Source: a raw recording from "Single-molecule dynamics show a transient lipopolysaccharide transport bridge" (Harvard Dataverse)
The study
The authors film single dye-labelled subunits (LptA, B, C, D or E) of the machine that carries LPS from the inner to the outer membrane. Some recordings are fast (0.1 s per frame) for tracking, others slower (0.5-1.3 s) for spot lifetimes. The collection also includes arabinose induction of LptC variants, LpxC inhibition, and controls.

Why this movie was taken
It is one of several lifetime recordings of labelled LptC, the inner-membrane-anchored subunit, in untreated bacteria (inferred live Escherichia coli). Grey is LptC fluorescence; tag and dye are unknown. TIRF lights only the cell side next to the coverslip. Cell outlines are not shown and no stimulus is recorded. These are the first 150 frames, 0.50 s apart (0-74.8 s), of a 400-frame, 200 s recording. It is a spot-rich 30.7 µm crop, enlarged 2x to 0.080 µm per pixel, lightly smoothed, with static background subtracted and fixed contrast; brightest objects saturate. There is no drift or bleach correction. Spots are diffraction-limited and may vanish by bleaching, blinking or leaving the lit zone; some may be dye on glass. Brightness and spot counts are not comparable between movies.

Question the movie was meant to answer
How long do individual LptC spots stay visible in one place, and do they move, appear or disappear?

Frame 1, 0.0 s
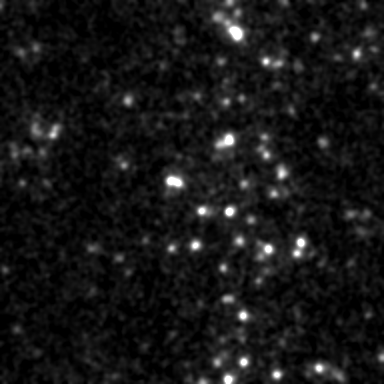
LptC is one part of the machine that moves newly made LPS from the inner membrane to the cell surface. From other work, the ATPase LptB drives LptF and LptG to pull LPS out of the inner membrane. LPS then passes to the periplasmic domain of LptC, which is held by a single transmembrane helix, and on through a bridge of LptA to LptD and LptE in the outer membrane. A free LptC should diffuse along the inner membrane, while one docked in a complete bridge should be held nearly still by the slow-moving outer-membrane proteins. How long a spot stays put could therefore report how long a bridge lasts, unless the dye bleaches or blinks first.

At the start, labelled LptC is scattered as dozens of separate spots, some in groups within a micrometre or two that could share one unseen cell. The compact, round spots probably mark molecules that barely moved during the exposure, and faint haze beside some may be mobile or poorly lit LptC. The few saturated or elongated spots probably hold several dyes, or could be dye on glass. One frame cannot separate docked from diffusing LptC, so persistence in place is the test.

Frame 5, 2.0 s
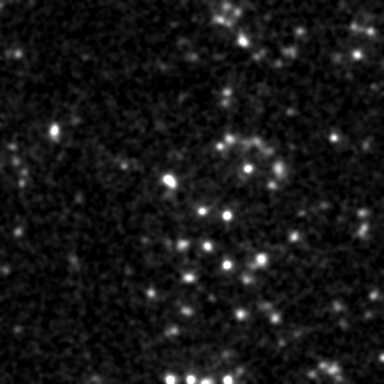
LptC behaves as a mixture of mobile and held molecules within these two seconds, consistent with some subunits diffusing in the inner membrane while others are docked or otherwise restrained. One central spot stays put in all five frames, while its neighbour shifts about 0.4 µm between 0.5 and 1.0 s and then holds. A row below them smears at 0.5 s and returns as compact spots in new places, as expected of LptC moving within one cell during the exposure.

To the right of that row, LptC holds for 1 s, blurs at 1.5 s and is compact again about 0.7 µm away at 2.0 s. This may be release and recapture, but half-second gaps cannot prove it is the same molecule. Another spot vanishes for two frames and returns near the same site, so blinking or exchange can mimic unbinding. The brightest upper object disperses into several dimmer spots, which favours overlapping mobile molecules over dye on glass there.

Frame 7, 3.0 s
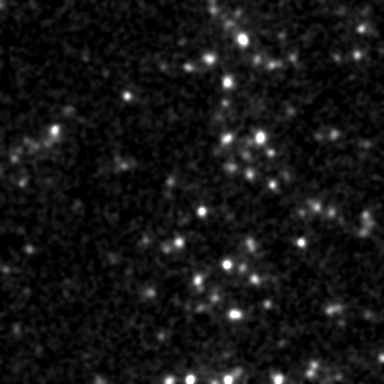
LptC keeps switching between confined and mobile behaviour, with no overall trend, as expected if single molecules dock and release independently. Two compact spots near the centre hold position through 2.0, 2.5 and 3.0 s, so those molecules are probably restrained, perhaps in a bridge. A third, equally sharp at 2.0 and 2.5 s, is gone at 3.0 s without dimming first. Such one-step loss suits a single dye bleaching or blinking, or LptC releasing and diffusing away; this frame cannot tell which.

To their right, the LptC that had shifted by 2.0 s fades into haze at 2.5 s, and a compact spot is back at 3.0 s within about 0.1 µm of the site held from 0 to 1.0 s. One molecule may have left and returned, or a second may have filled the same docking site. The saturated object left of the central pair breaks into diffuse patches at 2.5 s, leaving a dim remnant, which favours mobile LptC briefly overlapping. An isolated spot also appears in the upper left at 3.0 s, probably a molecule slowing, recovering from a blink or entering the lit zone.

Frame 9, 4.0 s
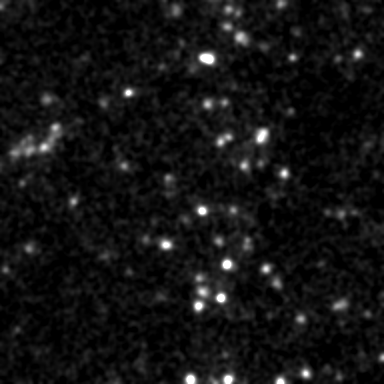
LptC still splits into restrained and mobile molecules, and the contrast is sharper because the upper central spot has now held its site since 0 s and the lower one since 1.0 s, each shifting by no more than about 0.1 µm. That is far less than the mobile LptC around them, so both are probably docked or otherwise immobilised, although dye on glass would look the same. The isolated upper-left molecule also persists but shifts about 0.3 µm, suggesting looser confinement.

Just below the central pair, LptC becomes bright and compact at 3.5 s and holds that site at 4.0 s, consistent with fresh capture, while its brighter neighbour dims and then disappears. A saturated object above the pair nearly vanishes at 3.5 s and returns, so a one-frame gap need not mean lasting release. At the far left, LptC spreads into haze along a curved band about 4 µm long, then resolves into several spots, as expected if mobile molecules are confined to one or two unseen cells.

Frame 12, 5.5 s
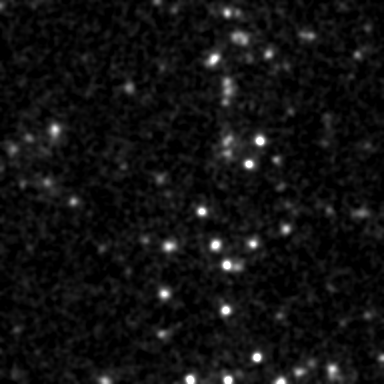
LptC's held states now appear to span different durations: the upper central molecule has kept its site for 5.5 s and the lower one for 4.5 s, while the one captured just below them at 3.5 s lasts only about a second. That molecule dims at 4.5 s, leaves its site by 5.0 s, when a faint smear lies over 1 µm away, and a sharp spot forms about 1 µm from the old site at 5.5 s. This fits release, diffusion and recapture, although a second molecule could explain it.

Upper right of the pair, two LptC spots settle at 4.5 s and stay fixed through 5.5 s; a third, nearer the lower edge, appears at 4.5 s and also holds. Between the central pair, two dim, blurred signals become bright, compact spots at 5.5 s, probably because slowing concentrates their light. The upper-left spot disappears at 4.5 and 5.0 s, then returns dimly about 0.4 µm away, so blinking or replacement still complicates its dwell time.

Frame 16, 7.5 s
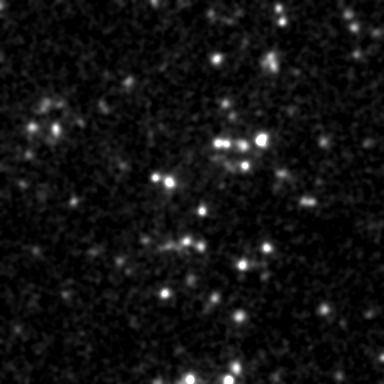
LptC's long holds now diverge: the lower central molecule, fixed within about 0.1 µm from 1.0 to 6.0 s, leaves its site by 6.5 s, while the upper one has kept its own for 7.5 s. After the loss, a blurred spot lies 1.2 µm from the old site at 7.0 s and is compact by 7.5 s, which fits release and recapture, though a different molecule could look the same. The persisting hold fits stable docking, with dye on glass not excluded. Of the three that settled at 4.5 s, one upper-right spot holds, the other shifts about 0.3 µm by 6.5 s and then holds, and the one near the lower edge is nearly gone at 6.5 s.

The two spots that sharpened at 5.5 s prove only loosely held. One dims and steps about 1.1 µm sideways over 1.5 s, as expected of constrained diffusion. The other shifts about 0.4 µm by 6.0 s, stays bright at 6.5 s and is absent at 7.0 s, with a compact spot 0.8 µm away at 7.5 s. Left of centre, a blurred signal resolves into two bright spots, so two LptC molecules probably slowed there. Farther below, another spot disappears for two frames and returns to its exact site, which favours blinking, or a lasting docking site being refilled.

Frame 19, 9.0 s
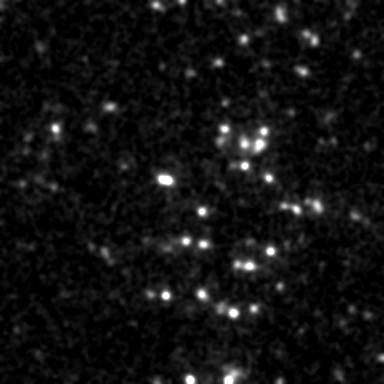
LptC keeps dividing into long-held and briefly held molecules. The upper central molecule has now kept its site for 9 s, so if it is one dye, bleaching need not end every hold sooner. Its neighbours move: one compact LptC steps about 0.4 µm between 7.5 and 8.0 s, then stays put for a second. A second, nearer the bottom edge, is blurred at 7.5 s and sharp and fixed from 8.0 s, probably because it has just been captured.

Between these two, a bright LptC blurs at 8.0 s, nearly disappears at 8.5 s, and a compact spot lies 0.6 µm away at 9.0 s. This suits release and recapture, though a different molecule is possible.

The two LptC left of centre that seemed to have slowed close into one elongated object by 9.0 s, so at least one was not firmly docked. Below the central spot, another pair merges and separates again, showing that a brighter spot can be passing overlap rather than assembly.

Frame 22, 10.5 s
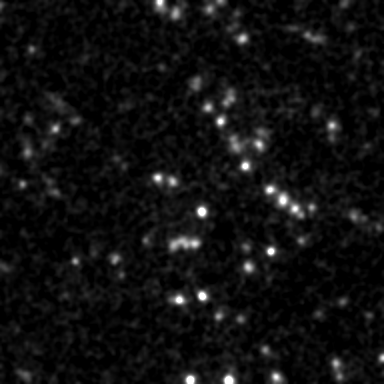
LptC shows a third behaviour between held and freely moving. A lone molecule above and to the right of the held central one stays fairly compact while shifting 0.3-0.4 µm per frame in roughly one direction, ending 0.9 µm away. It may be creeping along a membrane while bound to a partner, although a short diffusive path can look directed by chance.

Three others do not visibly move: the upper central molecule, now held for 10.5 s, one above and to its right, and one below and to its right, in place since 8.0 s. Docking fits, as does dye on glass. Another, in the lower row, blurs and dims at 10.0 s and is sharp again by 10.5 s within about 0.2 µm, perhaps a brief loosening or exchange.

The saturated object left of centre separates into two spots about 1.2 µm apart, so its brightness came from passing overlap, not stable assembly. The pair below the central molecule coalesces, then spreads along a 2 µm band, as expected of LptC diffusing within one cell.

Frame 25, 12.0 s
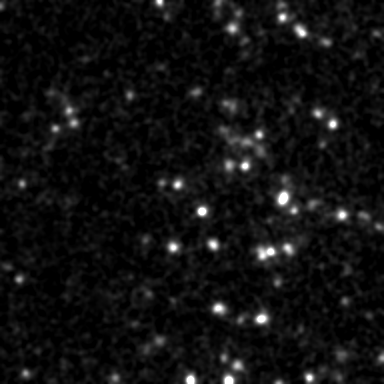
Docked and mobile LptC now appear side by side. The three molecules held earlier (upper central, and those above and below to its right) do not visibly shift through 12.0 s, extending the central hold to 12 s. Brighter, moving LptC gathers just below the lower-right one at 11.0 s, splits at 11.5 s and comes right against it by 12.0 s, while another briefly overlaps the upper-right one at 11.5 s. Neither held spot is displaced, which fits mobile LptC diffusing past docked subunits, though dye on glass would also stay put.

The band below the central molecule fades at 11.0 s and resolves by 12.0 s into two compact spots about 3 µm apart, as expected of LptC spreading and slowing within one cell. At the far right, hazy LptC sharpens into a bright spot at 12.0 s, probably a new capture. By contrast, a sharp spot above the centre is lost between 11.0 and 11.5 s, by release, bleaching or blinking.

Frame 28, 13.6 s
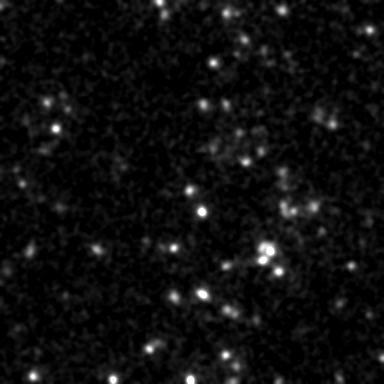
LptC stays split between long holds and fast exchange, and one recent stop proves very short. The upper central molecule has kept its site for 13.6 s and the lower-right one is still fixed, whereas the spot above and to its right lies about 0.4 µm from its old site at 13.1 s and dims by 13.6 s. If this is the same molecule, its restraint has loosened, which argues against dye stuck to glass there.

The spot at the far right, called a probable capture at 12.0 s, smears by 12.6 s and then disperses, so it was a momentary pause rather than lasting docking.

Around the lower-right molecule, LptC gathers into a saturated cluster at 13.1 s that separates into distinct spots by 13.6 s, again suggesting crowding without assembly. Above it, the saturated object stretches into a streak at 13.1 s and leaves only dim patches, while a fainter LptC beside it does not move. Neighbouring molecules therefore behave independently, probably because only some are docked.

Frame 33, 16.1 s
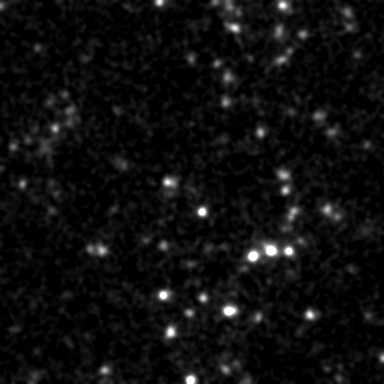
LptC keeps its long holds while neighbouring molecules rearrange around them, so restraint acts on individual molecules rather than whole patches of membrane. The upper central molecule has now kept its site for about 16 s. The lower-right one stays fixed as its crowd disperses, standing out as a separate compact spot by 15.1 s, then broadens at 16.1 s when another LptC probably overlaps it.

Below these, a third LptC holds one site from 14.1 to 16.1 s, long enough to suggest docking. The spot to its left appears at 15.1 s, keeps its position and dims sharply at 16.1 s. Dimming without displacement fits bleaching of one of several dyes or partial blinking better than simple release. Farther left, two dim signals become bright and compact at 16.1 s, probably newly slowed LptC.

Near the top, LptC merges into a saturated streak at 15.1 s and disperses by 15.6 s, as expected of mobile molecules crossing.

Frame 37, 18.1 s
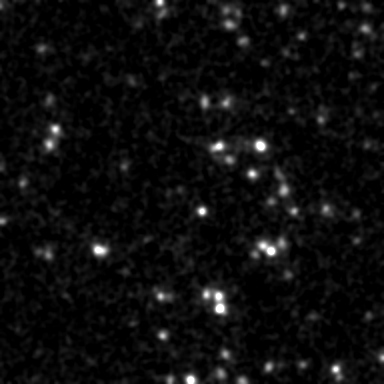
LptC keeps exchanging around a few long-held molecules, and two neighbours in one row now leave their sites in different ways. The upper central molecule has kept its position for about 18 s, and the lower-right one, the middle of a bright row of three, is also still fixed. The LptC to its right barely moves until 17.1 s, then shifts about 0.3 µm, and by 18.1 s is dimmer and roughly 0.6 µm farther on, which suggests release into diffusion. The one to its left dims without moving, leaving a weak remnant, so partial bleaching or blinking is likelier there. Meanwhile another LptC brightens beside the middle molecule.

Below the central molecule, a saturated spot disperses into haze by 16.6 s. A compact LptC forms about 1.4 µm away at 17.1 s and holds through 18.1 s while others gather beside it, consistent with recapture or a different molecule docking. Above the centre, LptC newly sharpens into bright spots, probably by slowing or overlapping.

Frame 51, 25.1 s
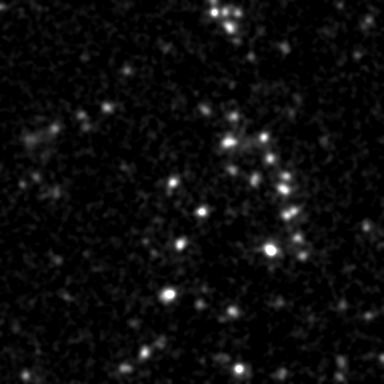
LptC still combines very long holds with rapid exchange: the upper central molecule has now kept its site for about 25 s without visibly shifting, and the lower-right one for about 17 s. Mobile LptC leaves, lines up beside the lower-right one in a bright streak at 22.6 s and has largely cleared by 24.1 s without displacing it. A dimmer spot above and to its right, fixed since about 11 s, also keeps its site for the full 7 s, so lasting restraint is not limited to bright objects. These holds fit stable docking, but the central one increasingly resembles dye on glass too.

Far left, a saturated spot stays fixed until 20.6 s, becomes two dimmer signals by 21.6 s and is gone by 25.1 s, suggesting several LptC molecules that separated and diffused, bleached or left the lit zone. In the lower group, one LptC settles for about 2 s and disappears by 22.6 s. At 25.1 s, hazy LptC to the upper right resolves into a curved chain of spots, probably slowed molecules in one or more neighbouring cells.

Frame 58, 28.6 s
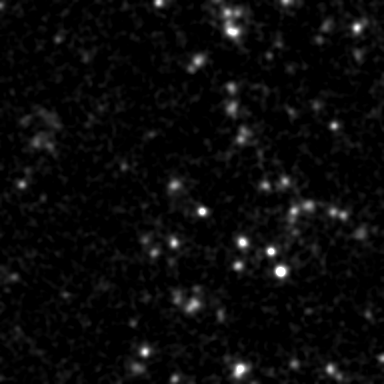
LptC now shows a long-held molecule and a mobile one sharing a spot, then separating. The lower-right molecule looks large and saturated at 25.1 and 25.6 s, but by 26.1 s it is smaller and a second signal lies about 1 µm to its left, so the extra brightness was probably passing overlap. It still holds its site after about 20 s, and the upper central one after about 28 s.

Above and to the right, two LptC sit within about 0.7 µm of each other until 28.1 s. By 28.6 s the brighter one is gone while its partner, held since about 11 s, keeps its site, as expected if docking or bleaching ends independently for each molecule.

The curved chain at 25.1 s largely disperses within half a second, re-forms along a similar arc at 28.1 s and loosens again, so most of those molecules only paused. Near the lower edge, LptC nearly vanishes at 27.1 s and returns to its site, which favours blinking over release.

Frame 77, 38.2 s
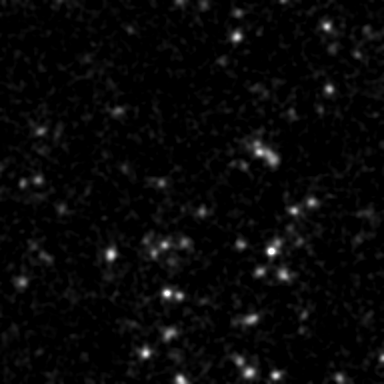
LptC's most persistent bright hold is now losing light without leaving its site, so bleaching, rather than release, may be starting to end it. The upper central molecule has stayed within about 0.1 µm for some 38 s, but it weakens after 31.6 s and is only a dim spot by 38.2 s. The lower-right molecule stays bright and fixed, after about 30 s, so a general loss of focus is unlikely. Several dyes bleaching in turn at one site would explain the gradual fade, though local tilt out of the lit zone is possible; fixed dye on glass could fade the same way. Bright LptC is also sparser across the field, with about 40% fewer such spots than in the first few seconds, as expected if dyes are bleaching faster than fresh ones arrive.

A third molecule, above and to the right of the lower-right one, has kept its site since about 11 s, and a new hold below and left of the centre begins at 33.6 s. To the left of the lower-right molecule, one site is nearly empty at 30.1 s, filled at 33.1 and 35.1 s, empty at 36.6 s and dimly filled again, which suggests blinking or repeated docking. Mobile LptC elsewhere forms saturated pairs at 33.1 and 35.1 s that separate or disperse within a few seconds, again fitting transient overlap.

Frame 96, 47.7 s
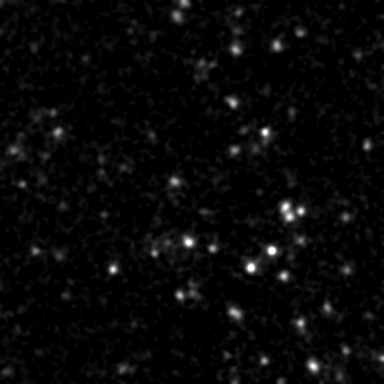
LptC's two longest bright holds have now parted: the upper central site falls to a faint, intermittent remnant by 39.7 s and does not recover by 47.7 s. The lower-right molecule stays saturated and fixed, after nearly 40 s. It is just as bright at 44.7 and 46.2 s, with no close neighbour, so its steady light is its own rather than passing overlap. Stable docking of one or more labelled LptC fits, but so does dye on glass. The third hold, above and to its right, lasts about 28 s, to 39.7 s; mobile LptC then crowds the site and nothing steady remains there.

Other molecules show intermediate holds. Below the lower-right one, LptC occupies one site from 39.7 to 46.2 s, brightens, dims, and is gone by 47.7 s, when a compact spot lies about 1.4 µm away. Release and recapture could explain this, though bleaching plus a different molecule would look the same. Below and left of the centre, LptC has kept its site since 33.6 s while its neighbour comes and goes, again suggesting independent restraint. At far lower left, another LptC settles at 45.2 s and stays. The tight trio above the lower-right molecule at 47.7 s is new and probably a passing encounter, since two spots there at 43.2 s had gone by 44.7 s.

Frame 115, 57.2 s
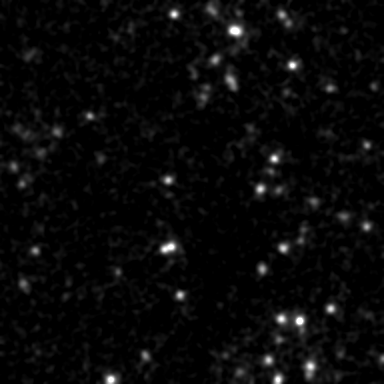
LptC's second very long bright hold now ends, abruptly rather than by fading: the lower-right molecule is still at full brightness at 48.2 s, partly dimmed at 48.7 s and gone at 49.2 s, after about 41 s at one site, and is not seen there again through 57.2 s. Such a complete loss suits release, or bleaching if one dye gave most of the light; stepwise bleaching of many dyes is less likely, though dye on glass could also bleach. Its bright neighbour is lost by 50.7 s. By contrast, the site below it that emptied after 46.2 s is lit again at 48.2 s in exactly the same place, which favours a blink or refilling over lasting release.

Other molecules stay restrained. Below the centre, one compact LptC keeps its site within about 0.1 µm for all 9.5 s, and for about 24 s in total, while neighbours gather beside it, form a tight trio at 52.2 s and leave. The far lower-left molecule also persists, now for about 12 s.

The trio above the lower-right site disperses by 49.2 s, confirming a passing encounter. Nearby, LptC resolves into a diagonal row at 50.7 s that has broken up by 52.2 s, probably mobile molecules briefly slowing.

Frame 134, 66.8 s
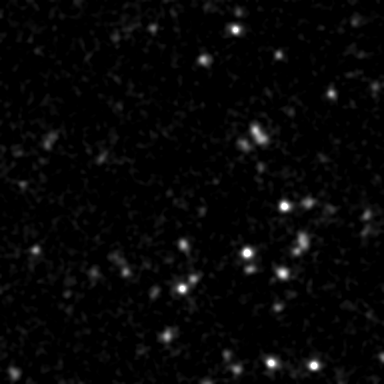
LptC still alternates between mobile and held states, and one upper-right event shows how two molecules can mimic release and recapture. A bright LptC there is already drifting before 57.2 s, dims by 58.2 s and brightens again. From 59.2 s a compact spot sits about 1.4 µm from the 57.2 s position while the first is still visible beside it through 60.7 s. The new spot, which then holds its site to 66.8 s, is therefore probably a second molecule that docked rather than the first one redocking.

Below the centre, the molecule held since 33.6 s is lost between 58.7 and 59.2 s, after about 25 s, with LptC appearing about 0.6 µm to either side. Loss without a long fade suits release, or bleaching of a single dye. Nearby, two LptC side by side keep their site until 62.2 s and fade to a single signal by 63.8 s and a faint one by 65.3 s. Losing light in place suits successive bleaching, and the spot about 1 µm away at 66.8 s may be a new arrival. The far lower-left molecule persists, now for about 22 s.

Near the lower edge, two bright LptC lie close to sites occupied at 57.2 s but not continuously since, so blinking or turnover is likelier than a single hold. To the right of centre, a trio at 62.2 s rearranges and disperses, again suggesting mobile LptC meeting briefly.

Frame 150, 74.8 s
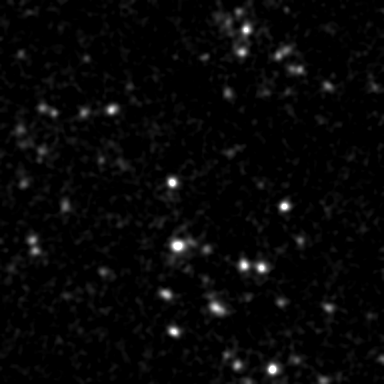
LptC remains divided into held and mobile molecules at the end of these frames, but far fewer are visible: bright spots have fallen by about 60% and all detectable ones by about half since the first few seconds. Gradual bleaching is the simplest reading, because both behaviours continue; the frames alone cannot rule out some LptC leaving the lit zone. A bright molecule right of centre keeps its site without visible displacement or sustained dimming through 74.8 s, as expected of docking, or of dye on glass. The far lower-left LptC also persists, now for about 30 s, while a second molecule comes to rest about 0.9 µm from it.

Below the right-hand molecule, two sites 1 µm apart flicker: both are bright at 69.3 s, the upper one is almost dark at 70.8 s and weakly lit again from 72.3 s. The upper site is the one that emptied and refilled in the first 3 s, and it has been dimly lit for much of the time since. Return to the same place favours blinking, or refilling of a docking site. Between these sites and the centre, LptC moves about 1 µm from 69.3 to 70.8 s, then appears paired, vanishes and is paired again, suggesting diffusion with brief pauses.

Below the centre, a saturated LptC present since 73.3 s is probably newly captured. At upper left, LptC resolves into a row about 5.5 µm long, probably molecules slowing in neighbouring cells.

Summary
LptC is anchored in the inner membrane and passes LPS from LptB2FG to the LptA bridge leading to the outer membrane. In this picture, free LptC diffuses and docked LptC stays nearly still, as another inner-membrane protein, TolA, does once a colicin ties it to outer-membrane proteins [PMC5852019]. The movie shows both behaviours throughout. From 0 to 12 s, some LptC blurred, shifted and sharpened again 0.4-1.3 µm away, while others held their sites as mobile molecules passed. Pauses lasted from under 1 s (far right, 12.0 s) to tens of seconds. The upper central molecule was already in place at 0 s, faded from about 32 s and fell to a faint remnant by 39.7 s. The lower-right one held from 8.0 s to 48.7 s, about 41 s, then was lost within about a second. Bright clusters usually dispersed within seconds, so most were probably passing overlap. Visible LptC thinned steadily: by 74.8 s about half of all spots, and 60% of the bright ones, were gone. Other untreated LptC recordings also thin out, so bleaching is the likely cause; the mixture of held and mobile molecules remained.

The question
The movie answers this partly. LptC spots clearly move, appear and disappear: compare 2.5 with 3.0 s, 4.5 with 5.5 s, and 17.1 with 18.1 s. Most spots leave a site within about 1 s, while roughly thirty sites, many dim, stay lit for 10 s or more. The longest bright holds are about 39 s (upper central) and 41 s (lower right), followed by about 28 s (above the lower right, 11-39.7 s) and 25 s (below the centre, 33.6-58.7 s). A dim far-left site and one at the right edge never moved in 74.8 s. These are visible lifetimes, not proven bridge lifetimes. Fading in place suggests bleaching, flicker at one site suggests blinking, and sudden loss could be release or bleaching. Half-second gaps and crowding also make identities uncertain: at 59.2-60.7 s an apparent redocking was probably two molecules visible together. Dye on glass is a serious rival for the longest holds. In a companion LptC recording with cell outlines, most spots lay in cells, but the three holds over 20 s lay at or just outside them.

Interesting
1. Second-long and tens-of-seconds holds coexist, even between neighbours. Short ones might be LptC meeting LptB2FG without completing a bridge, and long ones complete bridges. I am moderately sure of the range, but unsure of two classes. Bleaching-corrected lifetimes in LptA-depleted cells, counting only spots inside cell outlines, would test this.

2. Some sites go dark and refill. One to the right of centre empties and refills within 0-3 s, is dimly lit for much of the clip and flickers brightly again near 69 s; another refills between 30.1 and 38.2 s. Outer-membrane partners could mark lasting docking sites that accept successive LptC molecules. Confidence is low, because blinking or dye on glass fits too. Two-colour LptC, with LptD imaged alongside, would distinguish replacement from blinking.

3. One compact LptC crept 0.9 µm in about 1.5 s, ending at 10.5 s. It could be in a partial complex that drifts without an outer-membrane anchor. Confidence is low, since diffusion can look directed. Faster tracking with cell outlines, compared with LptB and LptD mobility, would test it.

